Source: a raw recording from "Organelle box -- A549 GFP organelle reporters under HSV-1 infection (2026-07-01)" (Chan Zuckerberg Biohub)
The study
Live human A549 lung adenocarcinoma cells, each well carrying one GFP-tagged organelle marker, are filmed uninfected or after adding mCherry-tagged herpes simplex virus 1 (HSV-1) at MOI 3.

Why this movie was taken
It is one field of many in a systematic collection, not chosen for what it shows, and may be uneventful. It is from infected well B1 (16 fields); uninfected control fields with the same marker come from well A1. Four panels show the same field: top left, GFP-NPM1 (nucleolus marker), a maximum projection that may not span the cells' whole depth; top right, label-free phase reconstructed from brightfield, one plane; bottom left, the virus's mCherry, which fills infected cells, one plane; bottom right, Hoechst (DNA), one plane. Spinning-disk confocal, 0.351 µm per pixel. Only 7 frames, at 0, 3, 6, 9, 12, 15 and 18 h after virus addition, so cells can move, divide or detach unseen between frames. Fluorescence is shown at fixed contrast with gamma 0.7; the brightest parts can saturate. Bleaching, drift and focus are not corrected. Fields of one well may overlap and are not independent replicates.

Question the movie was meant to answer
Do NPM1 signal, nuclei, cell shape and viral mCherry change over 18 h after virus is added, and if so when and in which cells?

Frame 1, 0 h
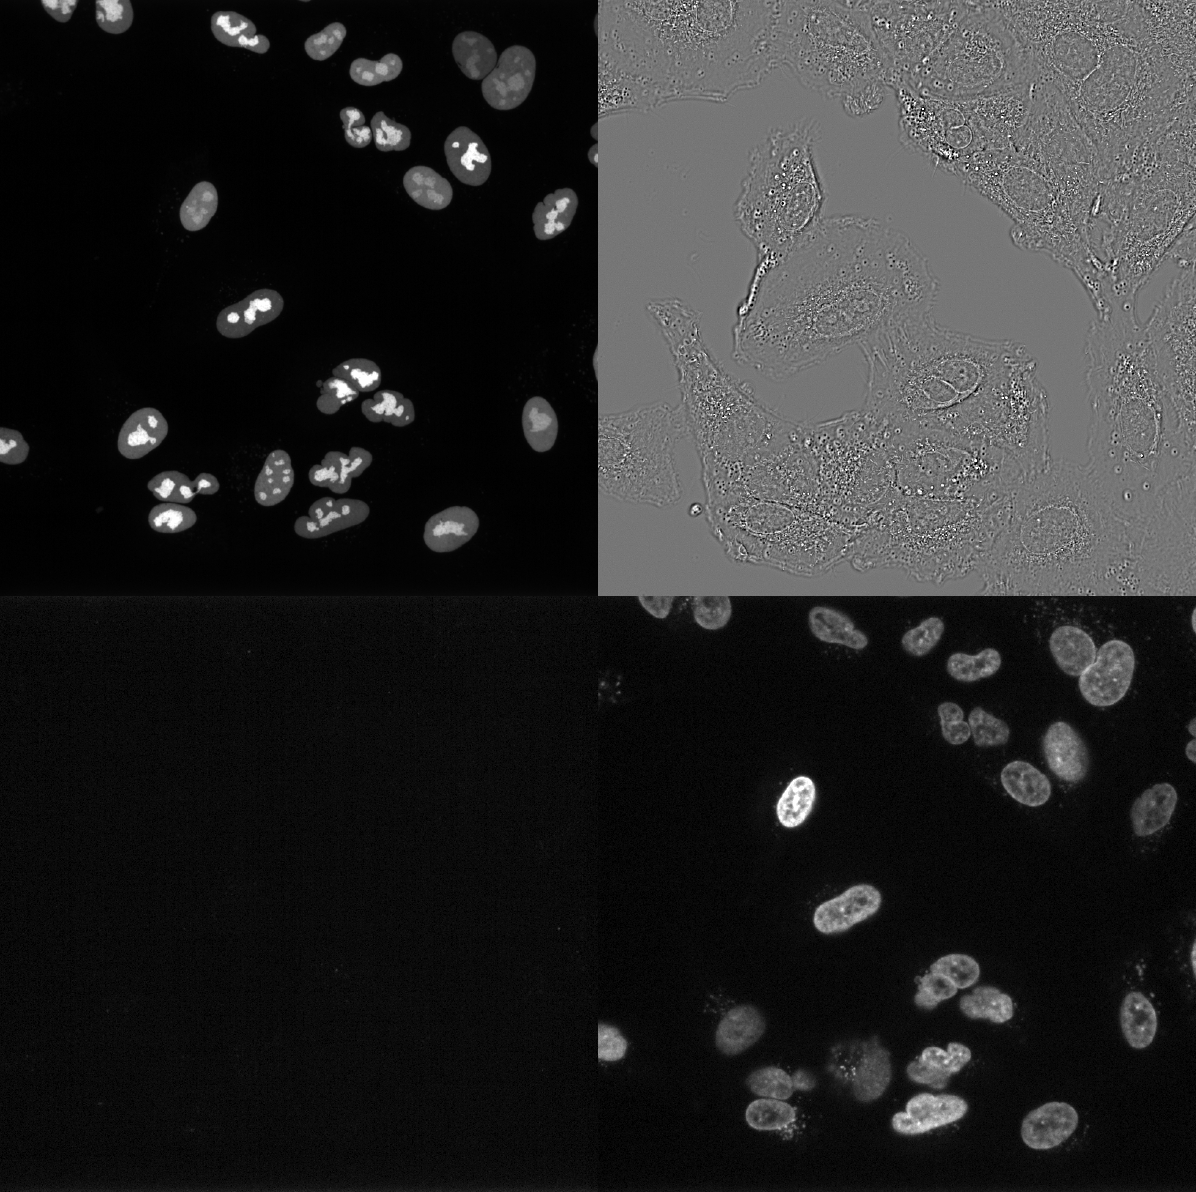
These A549 cells are at their starting point: spread, adherent epithelial cells with intact interphase nuclei and no detectable viral expression. Phase shows flat cells with thin margins and granular cytoplasm, grouped around open, cell-free ground. GFP-NPM1 concentrates in the nucleoli, where ribosomal RNA is made and assembled into subunits; NPM1 is known to help form their outer granular component, while exchanging with a nucleoplasmic pool. Here most nuclei hold several compact or fused, irregular nucleoli above a dimmer nucleoplasm. Brightness and nucleolar contrast differ widely between cells, probably through unequal tag expression, so each cell is best compared with itself later. Several nuclei are already lobed or paired with small satellite bodies, so such shapes cannot later be blamed on virus. One isolated cell has an unusually Hoechst-bright, compact nucleus with weak nucleolar contrast, perhaps stressed or at a different cell-cycle stage.

The experiment probes what HSV-1 does to this nucleus. From other work, capsids deliver DNA through nuclear pores, and viral replication compartments then grow, push chromatin outward and disturb nucleoli. At MOI 3 most cells should receive virus, but mCherry must first be made, so its near-empty panel is expected and does not tell us which cells have been entered.

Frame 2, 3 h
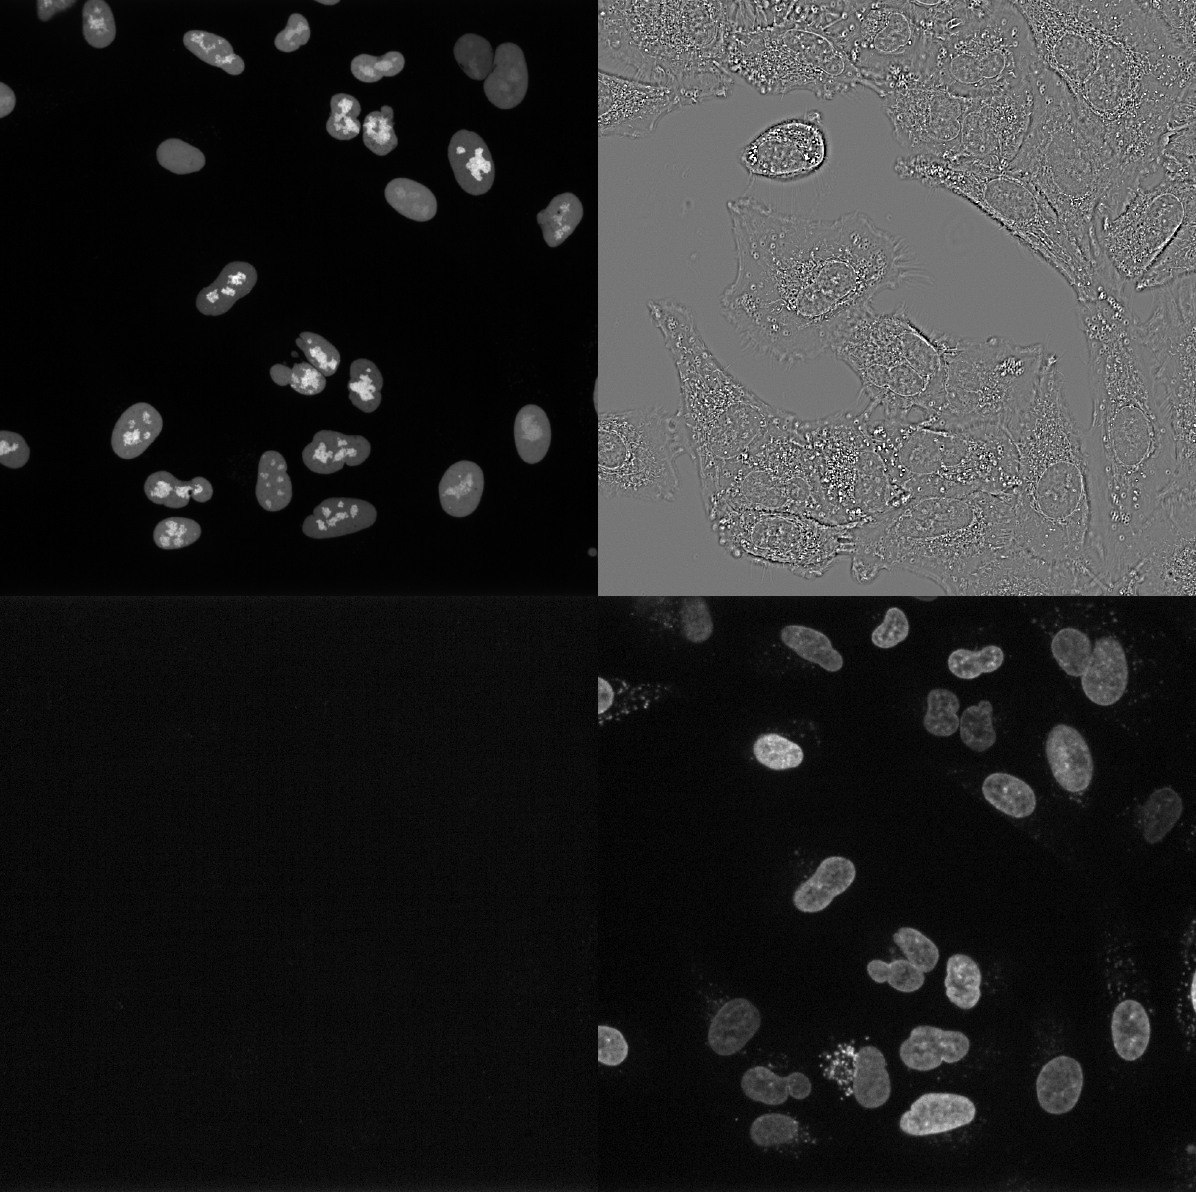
NPM1 is leaving its compact nucleolar store in many cells before any viral mCherry is detectable. Smooth, fused nucleoli have become dimmer, ragged clusters of granules: typical nucleolar-to-nucleoplasmic contrast falls from about 4 to 2.5, while the nucleoplasm stays about as bright or slightly brighter. In the isolated cell and a few other weakly labelled nuclei, nucleolar contrast has almost disappeared. Bleaching would dim nucleoli without breaking up their outlines, so the granular component is probably loosening and releasing NPM1, though the nucleoplasm gains little and some nuclei lose total signal. Many Hoechst-dark nucleolar gaps are also less distinct, although a focus change could contribute in this single plane.

Uninfected cells imaged the same way keep compact, high-contrast nucleoli over these three hours, so Hoechst and illumination alone do not cause this. Early viral gene expression, or entry itself, is the likelier disturbance of ribosome production, although only one uninfected well is available.

The isolated cell has also pulled in its margins and rounded up away from its neighbour. Its nucleus remains intact, with no visible mitotic chromosomes, so this looks like retraction rather than division. Most other cells remain spread.

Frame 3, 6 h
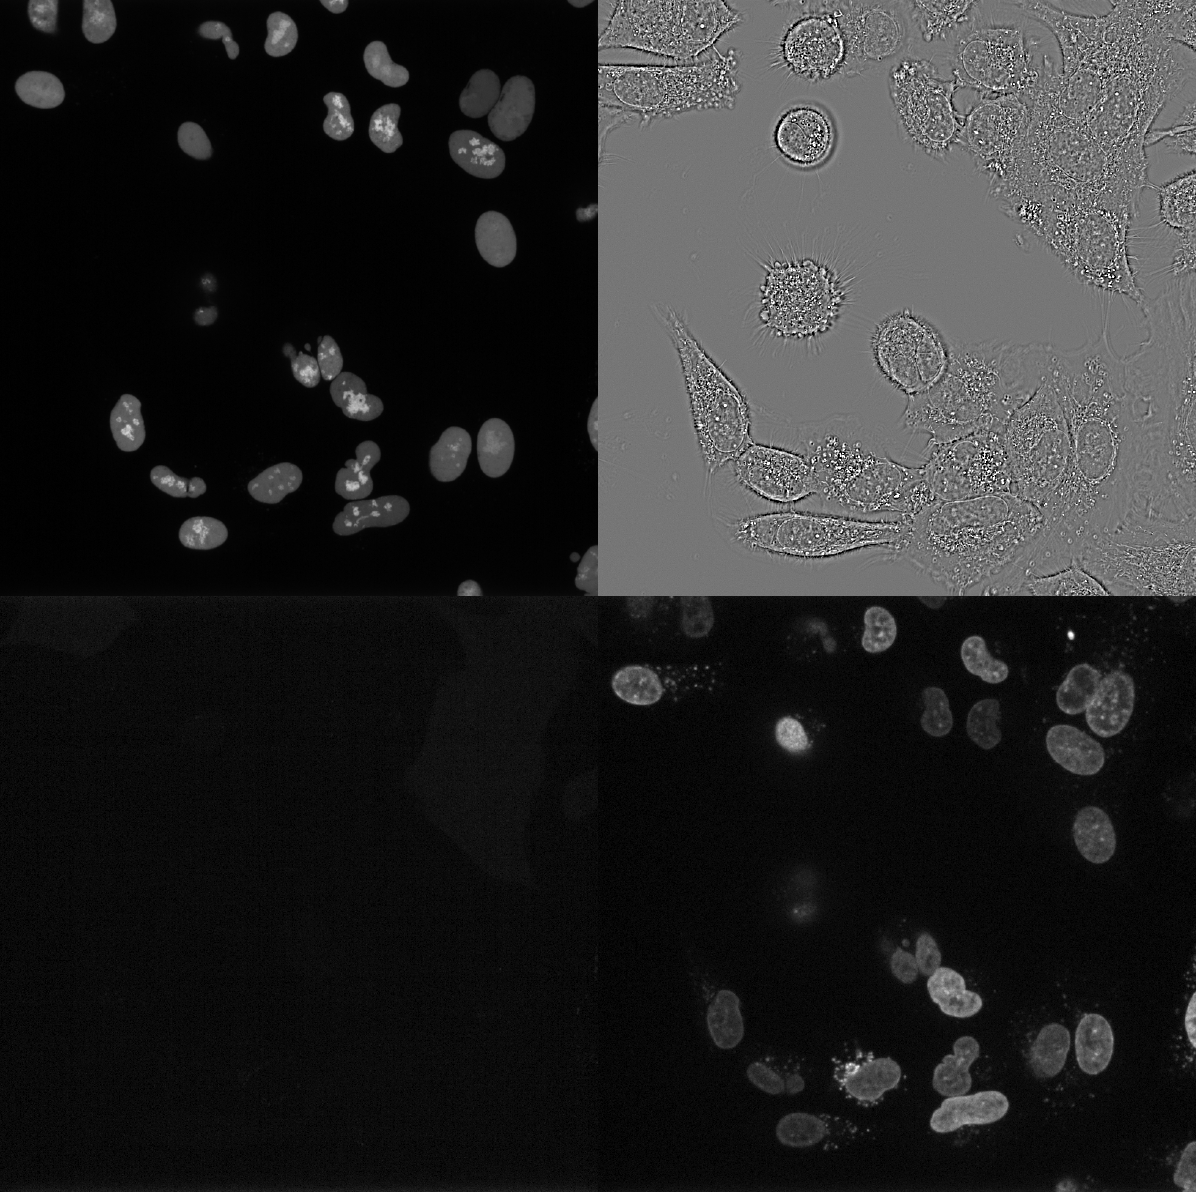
Viral gene expression is now just detectable: mCherry faintly fills part of the flat sheet at upper right, a spread cell at the upper left edge and a cell at the right edge. In the sheet the signal spans several nuclei without clear borders, so neighbours may each be infected or may have fused; it is too weak to tell.

Within this sheet, one nucleus's compact NPM1 mass has broken into separate granules and others show nearly uniform NPM1. The isolated cell, which lost nucleolar contrast earlier, has at most a trace of mCherry, several times weaker than the sheet. NPM1 release therefore does not scale with the reporter, but a dim cell cannot be assumed uninfected.

Many cells have meanwhile lost adhesion area. The isolated cell is now spherical with a smaller nucleus, and the central cell has collapsed onto radiating retraction fibres. Its two dim NPM1 patches are probably nuclear lobes lifted partly out of the imaged depth, not proven fragmentation. Uninfected cells stay spread and keep their nucleoli at this time, so infection probably drives this actin and adhesion change, even where mCherry is barely made; yet the most strongly expressing sheet stays flat.

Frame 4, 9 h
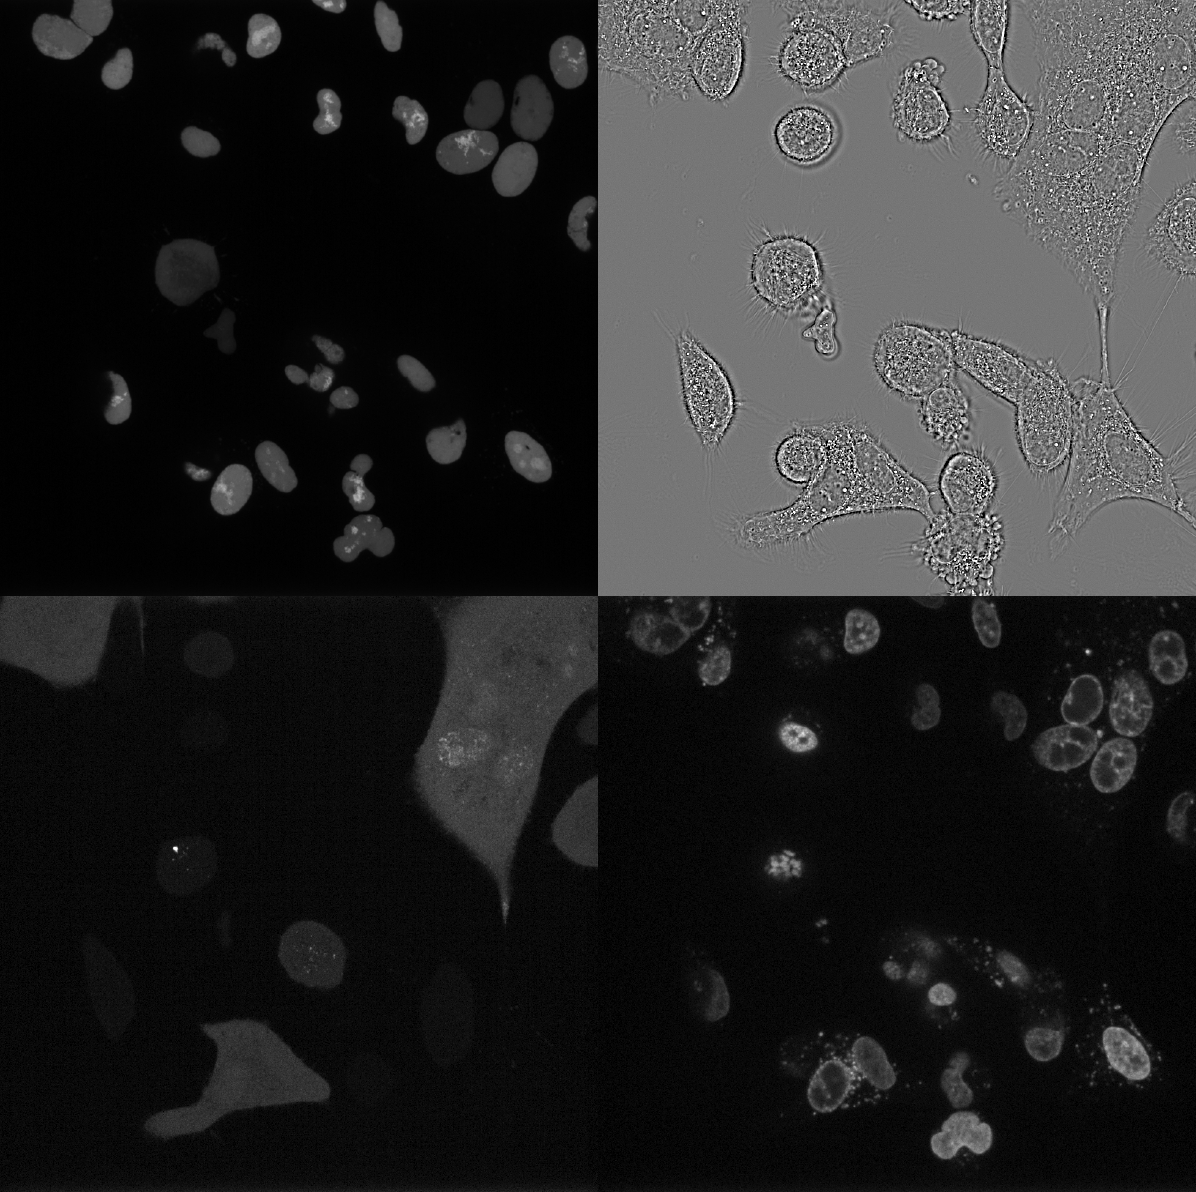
Viral gene expression is now strong, and nuclei within mCherry-positive cells are reorganising. In the upper-right sheet, mCherry spreads evenly across several nuclei without visible borders and the nuclei sit closer together, so fusion by viral glycoproteins now looks likely. A second mCherry-filled body, below, holds two nuclei that probably came from separate cells. Chromatin in most of these nuclei has moved toward the rim around Hoechst-dark spaces, probably growing replication compartments, which are known to push host chromatin outward (PMC6832731); one nucleus in the sheet stays speckled and one in the lower body has only a faint rim. Two sheet nuclei also contain mCherry puncta of unknown nature. NPM1 in these bodies is nearly uniform or drawn into branching strands, whereas one spread, mCherry-negative cell at lower right keeps discrete nucleoli.

The central cell now has condensed, chromosome-like DNA and NPM1 throughout its cytoplasm, so its nuclear envelope has broken down, most likely in mitosis. Its earlier rounding may therefore have been partly mitotic, though a budded fragment with Hoechst specks suggests abnormal division or dying. Elsewhere rounding has spread, often in cells with little mCherry, while the brightest remain flat.

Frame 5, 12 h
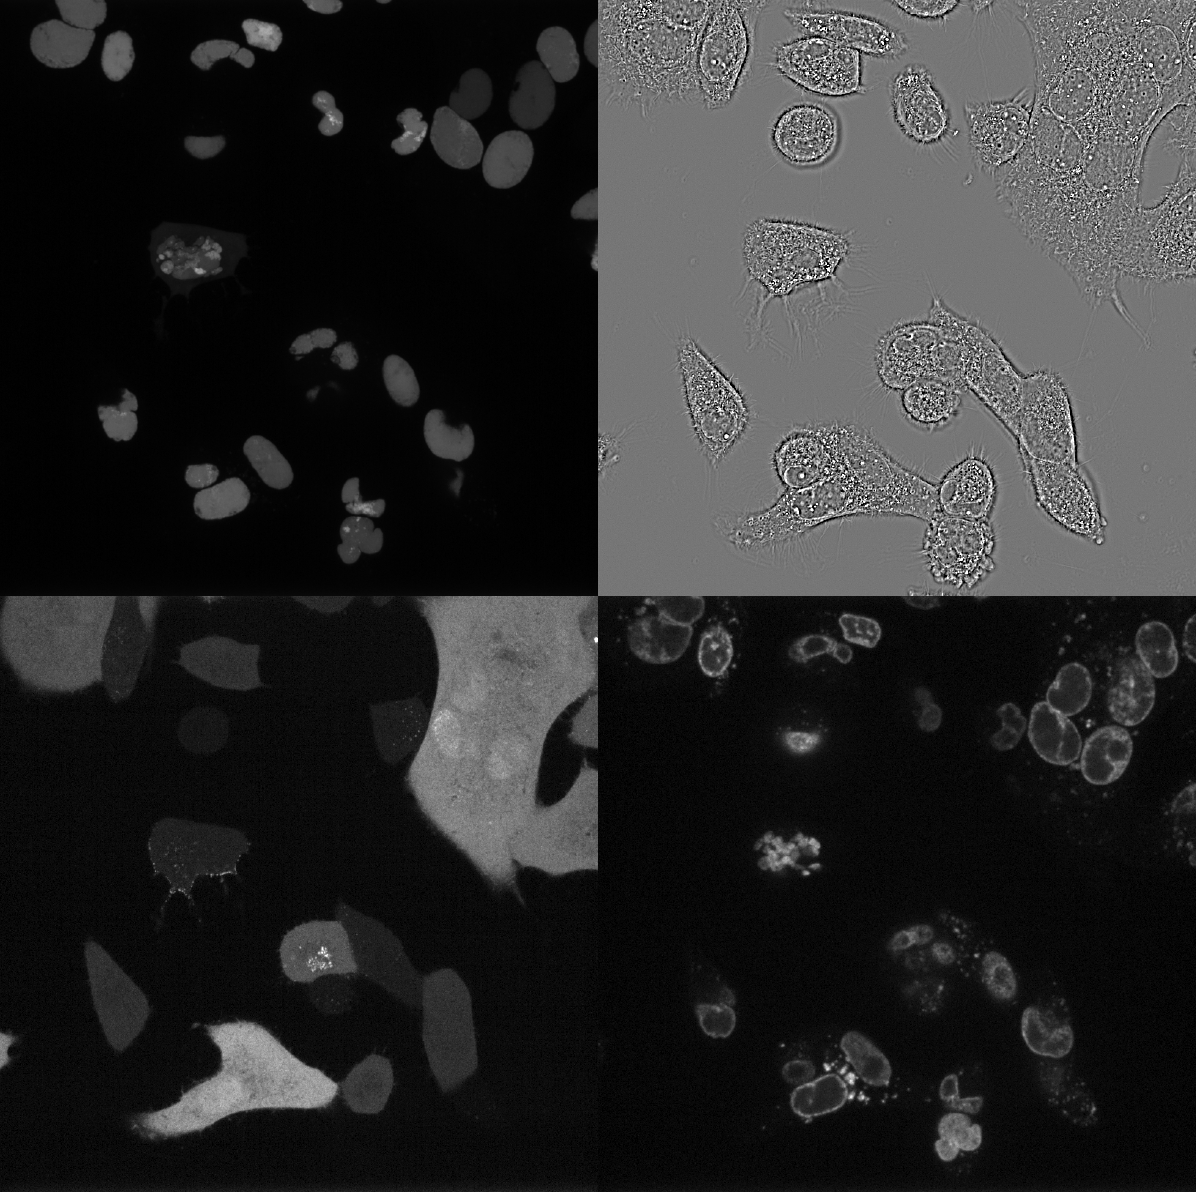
Infection has become visible across much of this field. mCherry rises steeply in the two flat bodies and appears in the spindle-shaped left cell, both cells near the top, and several others. The mCherry-positive cell at the right edge has spread into contact with the large sheet below a remaining gap. It is slightly dimmer than the sheet and no clear membrane is resolved between them, so contact is certain but fusion is not. Elsewhere one bright central cell meets a dim neighbour at a sharp mCherry step, so their membranes are probably intact.

In the large multinucleate sheet, the earlier NPM1 strands have dispersed to near uniformity, and the mCherry puncta have given way to diffuse nuclear signal. More nuclei show chromatin rims around dark spaces, probably expanding replication compartments.

The mitotic cell has reflattened without visibly dividing. Its chromatin is already a cluster of many small rounded bodies, with NPM1 concentrated in patches among them and some still cytoplasmic. This suggests mitotic slippage, with envelopes re-forming around scattered chromosome groups. The rounded cell near the top has also respread, so rounding was not simply terminal. The spread cell that kept discrete nucleoli is probably the one now drawn up at the tail of the nearby chain, with very faint mCherry.

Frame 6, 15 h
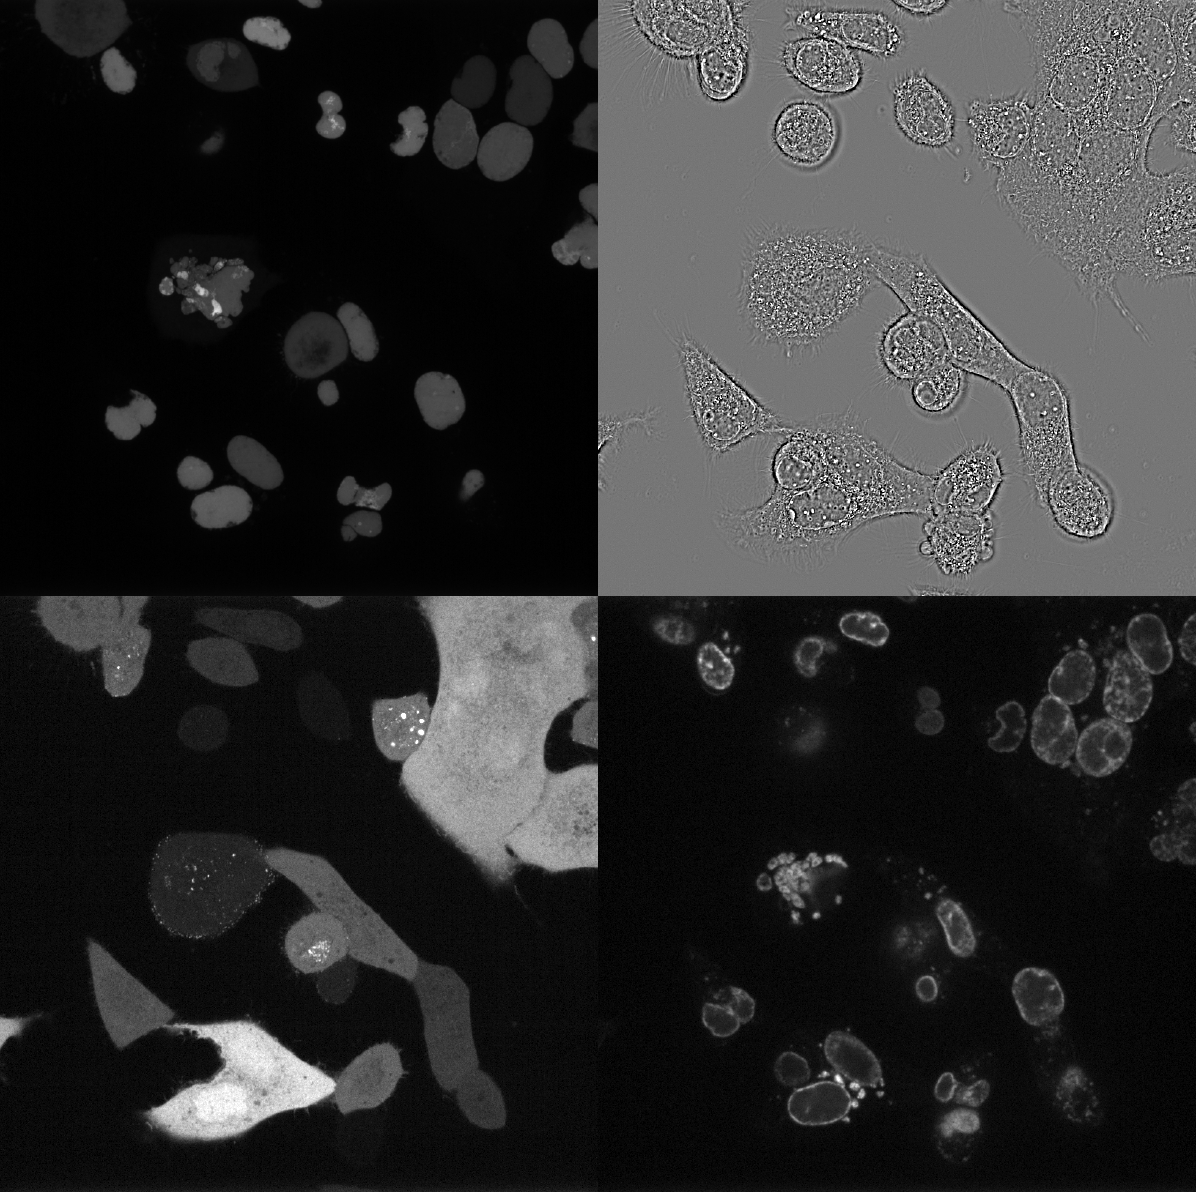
Infection keeps building, and nuclear confinement of NPM1 is now failing in some mCherry-positive cells. The central rounded cell, a cell near the top and the upper-left body have dim NPM1 across the cell body. The upper-left body was flat, apparently binucleate and NPM1-confining three hours ago; it has now pulled in on retraction fibres, so early strong expression in a flat body does not protect it. Nuclear-envelope leakage or mitotic breakdown could explain the spread of NPM1; Hoechst is too blurred in the rounded cell to decide, but the top cell keeps a distinct nucleus, favouring leakage there. Nuclei in the large sheet still retain uniform NPM1 and chromatin rims.

The slipped mitotic cell has spread further, and its cluster of small chromatin bodies has loosened, many ringed by Hoechst and holding NPM1. Beside them NPM1 fills one larger, Hoechst-poor compartment, perhaps a nucleus with little DNA or one partly out of the Hoechst plane. Its cytoplasmic NPM1 has fallen, which fits re-import into micronuclei. Its mCherry remains faint and punctate.

mCherry rises in both flat bodies and the elongated cell, and several-fold in the sheet's small neighbour, which gains large bright foci, perhaps vesicles or aggregates. Sharp borders persist at most contacts, and a distinct one separates the right-edge cell from the sheet.

